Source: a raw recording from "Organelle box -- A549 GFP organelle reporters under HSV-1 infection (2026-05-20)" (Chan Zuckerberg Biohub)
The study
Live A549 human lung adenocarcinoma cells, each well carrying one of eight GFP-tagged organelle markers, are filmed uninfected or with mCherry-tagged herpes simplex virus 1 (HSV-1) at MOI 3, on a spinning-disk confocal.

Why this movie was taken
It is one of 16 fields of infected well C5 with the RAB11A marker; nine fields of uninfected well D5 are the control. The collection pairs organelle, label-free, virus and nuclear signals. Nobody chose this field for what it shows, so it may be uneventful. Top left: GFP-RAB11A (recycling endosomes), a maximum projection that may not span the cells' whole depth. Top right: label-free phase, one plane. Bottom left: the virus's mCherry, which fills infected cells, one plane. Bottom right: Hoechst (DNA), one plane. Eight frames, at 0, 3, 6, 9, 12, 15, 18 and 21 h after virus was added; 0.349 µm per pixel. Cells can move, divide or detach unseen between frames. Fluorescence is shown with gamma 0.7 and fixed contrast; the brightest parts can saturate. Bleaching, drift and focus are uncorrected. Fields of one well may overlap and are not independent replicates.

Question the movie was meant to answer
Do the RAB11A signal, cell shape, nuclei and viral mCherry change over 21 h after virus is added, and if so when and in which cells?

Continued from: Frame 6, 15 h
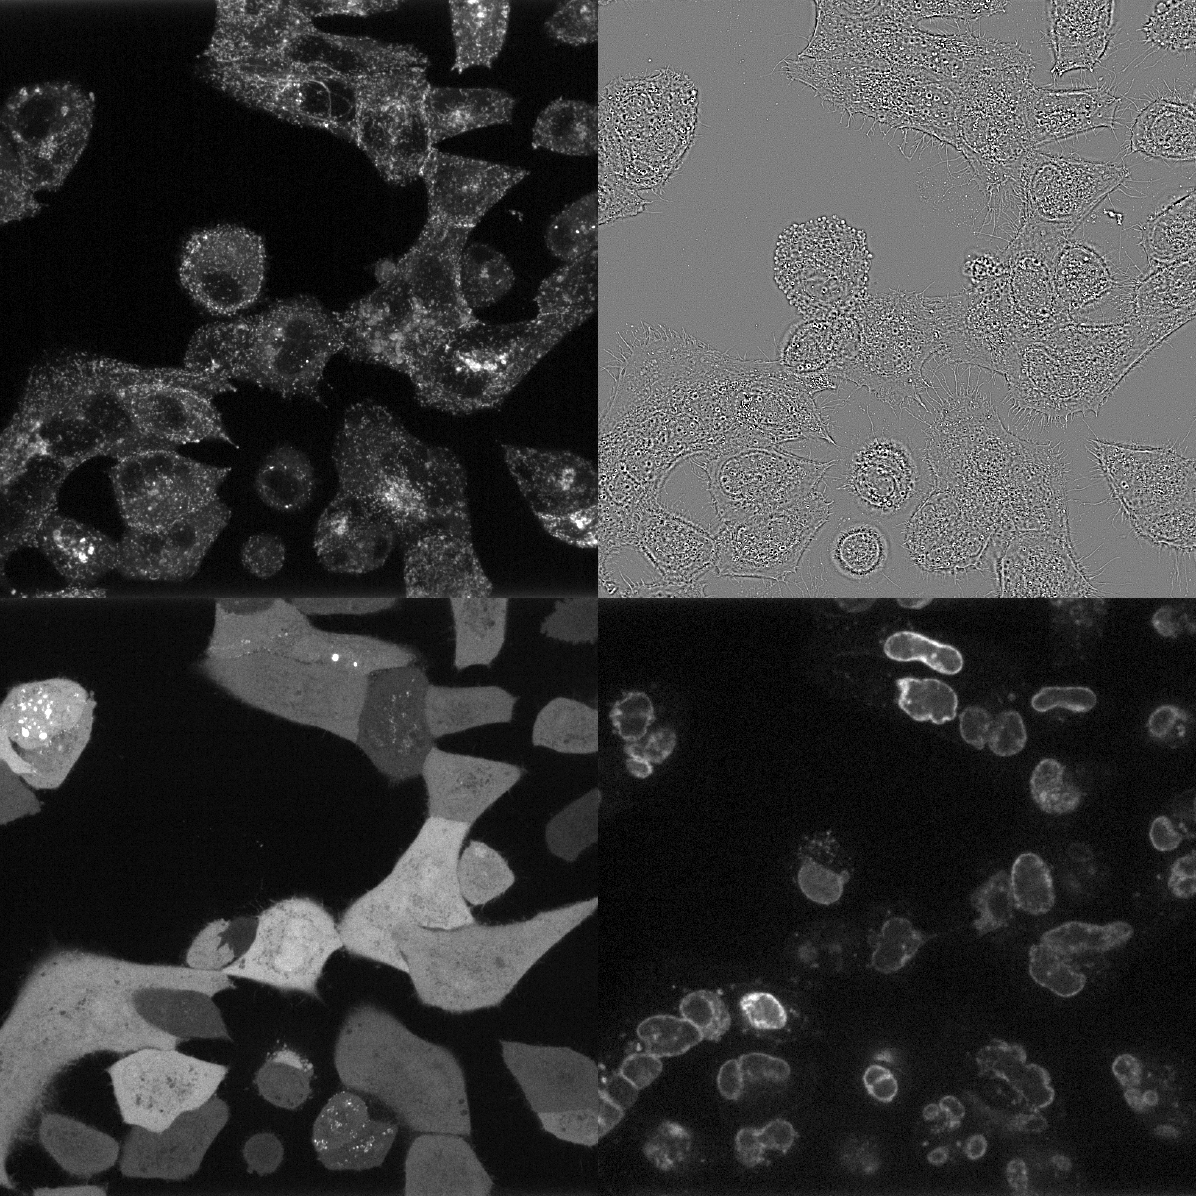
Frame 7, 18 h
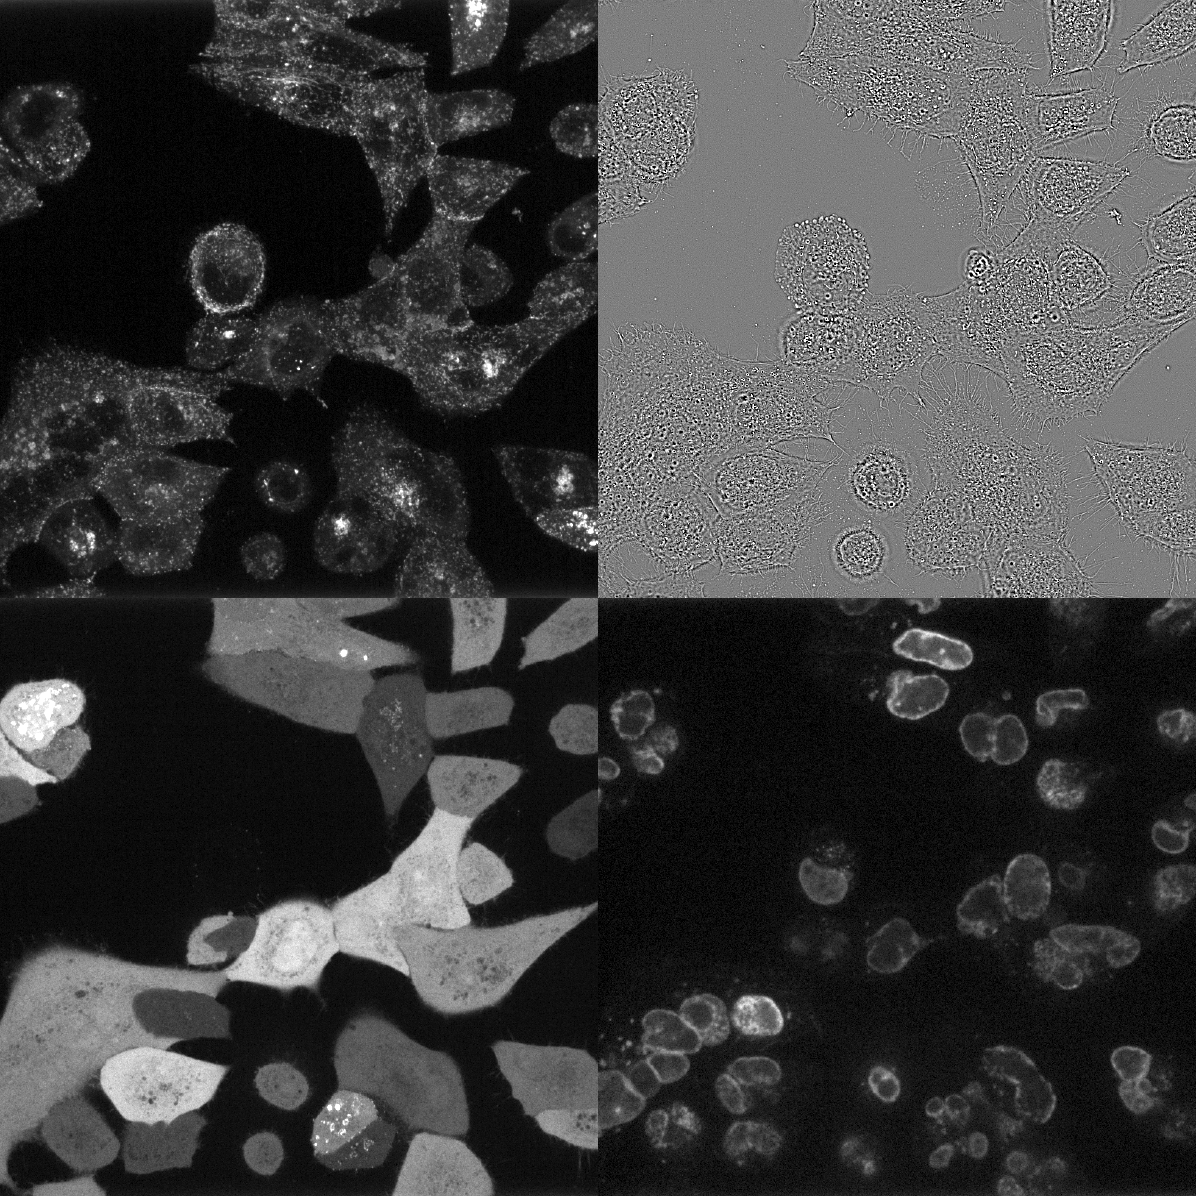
Viral gene expression is now diverging between cells: mCherry still climbs in the joined central cells and their strong lower-left neighbour, but levels off or dips in several dim cells and the lower member of the upper pair. In the two-part rounded cell below, one part brightens while the other stays dim, so these are probably overlapping cells. Some of its mCherry puncta have become rings, which suggests membrane-bounded vesicles more than solid aggregates.

Recycling endosomes now gather beside the nucleus in more cells, including the small cell interdigitating near the centre, the rounded two-part cell and cells at the lower-right edge. Uninfected cells at this age keep mostly fine, scattered puncta with soft perinuclear foci, so the coarse clustering probably belongs to infection. In the right-hand central cell, the cluster lies among multiplying spots that exclude mCherry, probably swollen endosomes or other vacuoles; similar spots mark several other cells without matching RAB11A clusters. Clustering could reflect membrane rerouting for viral envelopment or general stress; the brightest joined central cells lack such compact clusters.

The beaded cell remains almost mCherry-negative, but RAB11A has brightened around its margin and its chromatin is perhaps starting to clear into a rim. The dim cell beside the upper pair has extended a tail again, so its withdrawal was reversible. The upper pair's nuclei have largely smoothed, so their scalloping at 15 h was not lasting damage.

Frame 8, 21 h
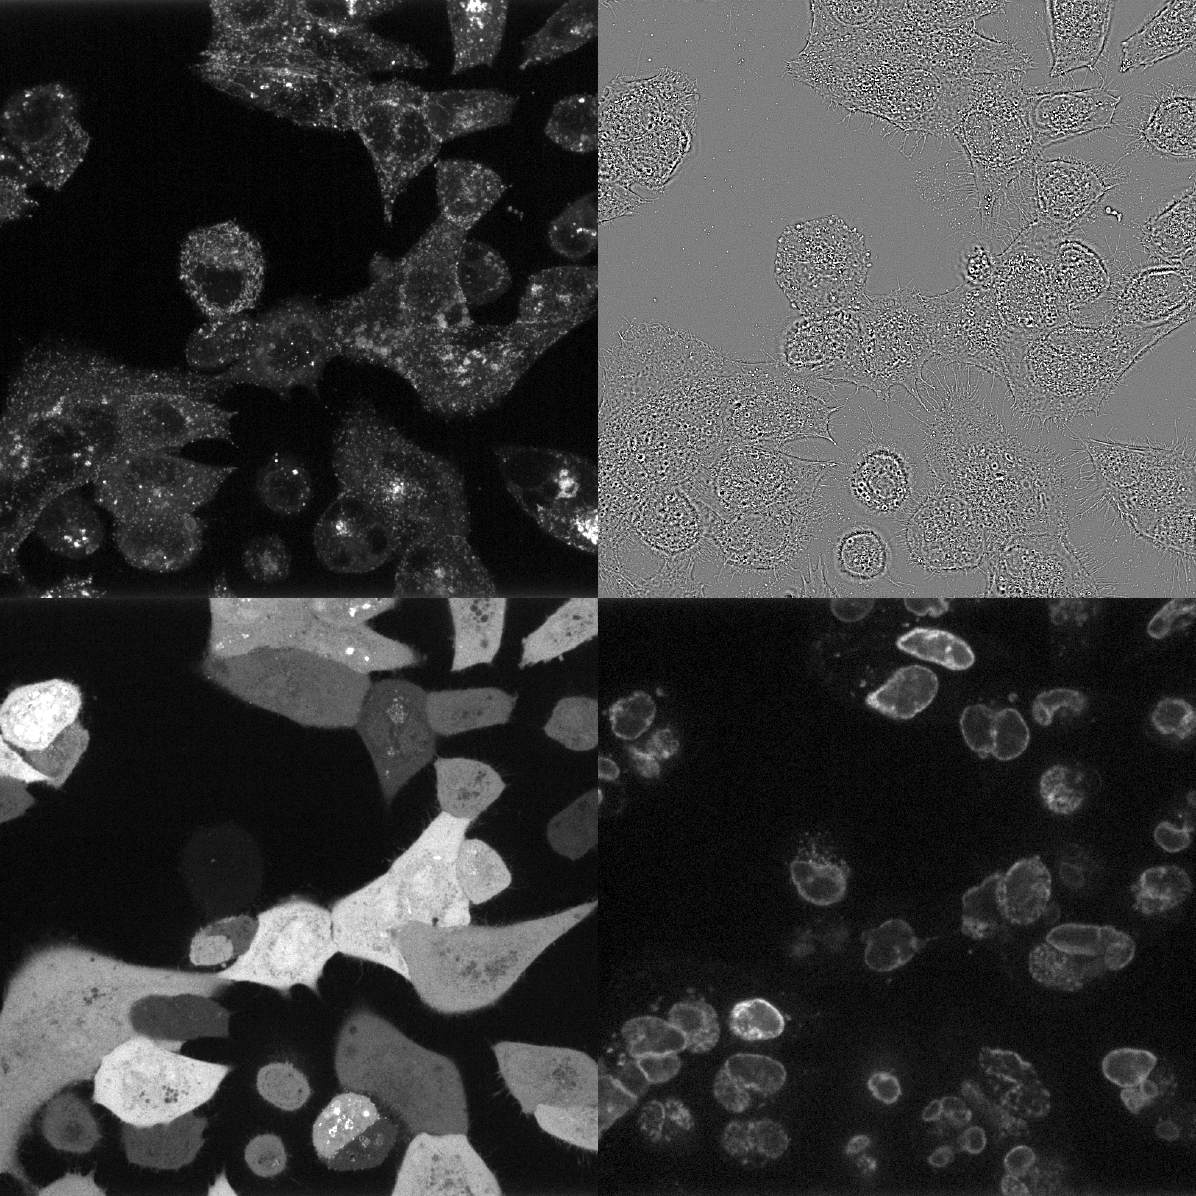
The beaded cell in the gap, the field's longest holdout, has begun viral gene expression: faint, even mCherry fills its outline, and its nucleus, uniform until 15 h, now has a clear DNA rim around dim interiors. Reporter onset and chromatin displacement thus arrive together in this cell, which makes focus an unlikely cause of the rim. Its RAB11A puncta surround the nucleus rather than concentrating at the margin. So late an onset could mean a slow first infection or, probably, infection by progeny virus from neighbours; the movie cannot separate them.

Elsewhere mCherry still rises by about a tenth in the joined central cells and slightly more in their upper part, while the large right-hand central cell has nearly levelled off at a much lower value. Its RAB11A cluster has dispersed into scattered puncta, yet the mCherry-excluding spots remain, which weakens my suggestion that they are swollen recycling endosomes. The small interdigitating cell has also lost its cluster, but clusters persist in the rounded two-part cell and at the lower-right and upper-right edges, so gathering is transient only in some cells. The interdigitating pair has rearranged without mixing mCherry, again arguing against fusion.

The large lower cell's nucleus is deeply scalloped, and granular chromatin replaces clean rims in several central nuclei, suggesting continued remodelling. Most infected cells remain attached at 21 h, with no widespread lysis visible.

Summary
RAB11A marks recycling endosomes, which return membrane and receptors to the surface; HSV-1 replicates its DNA in the nucleus and needs cytoplasmic membranes, including Rab11-dependent ones, for its envelope (PMC8262985). At 0 h the A549 cells formed flat, joined sheets with scattered RAB11A puncta and some juxtanuclear foci. Retraction began locally by 3 h, before any mCherry, and cell cover fell from 73% to about half by 9 h. One central cell apparently divided between 3 and 6 h, leaving its daughters joined by a DNA strand. Viral gene expression first became detectable in a few cells at 6 h, spread through much of the field by 9 h and rose steeply by 12 h. DNA rims around dim nuclear interiors, suspected at 6 h, were widespread by 12 h, consistent with replication compartments displacing chromatin; some nuclei later turned granular or scalloped. From 15 h neighbouring cells' mCherry levels diverged, keeping sharp boundaries that argue against widespread fusion. Recycling endosomes gathered into coarser clusters, some transient, some persistent. The beaded cell became clearly positive only at 21 h, with most infected cells still attached.

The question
Yes, all four change. mCherry is absent at 0 and 3 h, present in a few cells at 6 h, widespread at 9–12 h, and clear in the last holdout at 21 h. Nuclei gain DNA rims in positive cells from 6 h, commonly from 9–12 h, with scalloping at 15–21 h in some; focus and bleaching limit intensity comparisons, but rims of this kind do not become common in the uninfected fields. Cell cover falls mainly at 3–9 h, starting in mCherry-negative cells, and does not recover across the field by 21 h, although single cells re-spread; three uninfected fields instead fill to 97% or more in at least two, with dividing cells visible, so retraction is associated with the infected well. RAB11A: the share of cell area in large bright clusters roughly triples in this field and rises three- to sixfold in two others of the well, but falls by about half or more in uninfected fields, although individual cells follow different courses. Rounding could add to the projected signal. One infected and one uninfected well support, but cannot prove, that virus is the cause.

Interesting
1. Retraction preceded detectable viral expression and reversed in some cells while expression rose: the upper pair narrowed by 6 h and was broader again at 9 h, though not as broad as at 0 h. Uninfected fields did not retract. An early response to virus, or to something added with it, is likely; the mechanism is unknown. Compare mock, UV-inactivated and live virus, imaged every few minutes.

2. Early onset did not predict high expression. The upper pair's lower member was positive at 6 h but half as bright as its partner at 21 h, while later central cells became among the brightest. Genome dose, host defence or cell state could set the plateau. Moderately sure, since thickness affects one-plane signal. Track many cells with volume measurements, then count viral genomes by FISH.

3. Spots excluding mCherry appear from 15 h in the strong lower-left and upper-right cells and multiply in many others by 18–21 h; in the right-hand central cell they outlast its RAB11A cluster. They may be vacuoles, lipid droplets or swollen endosomes; their identity is a guess. Test with LAMP1, EEA1 and lipid dyes, then correlative electron microscopy.

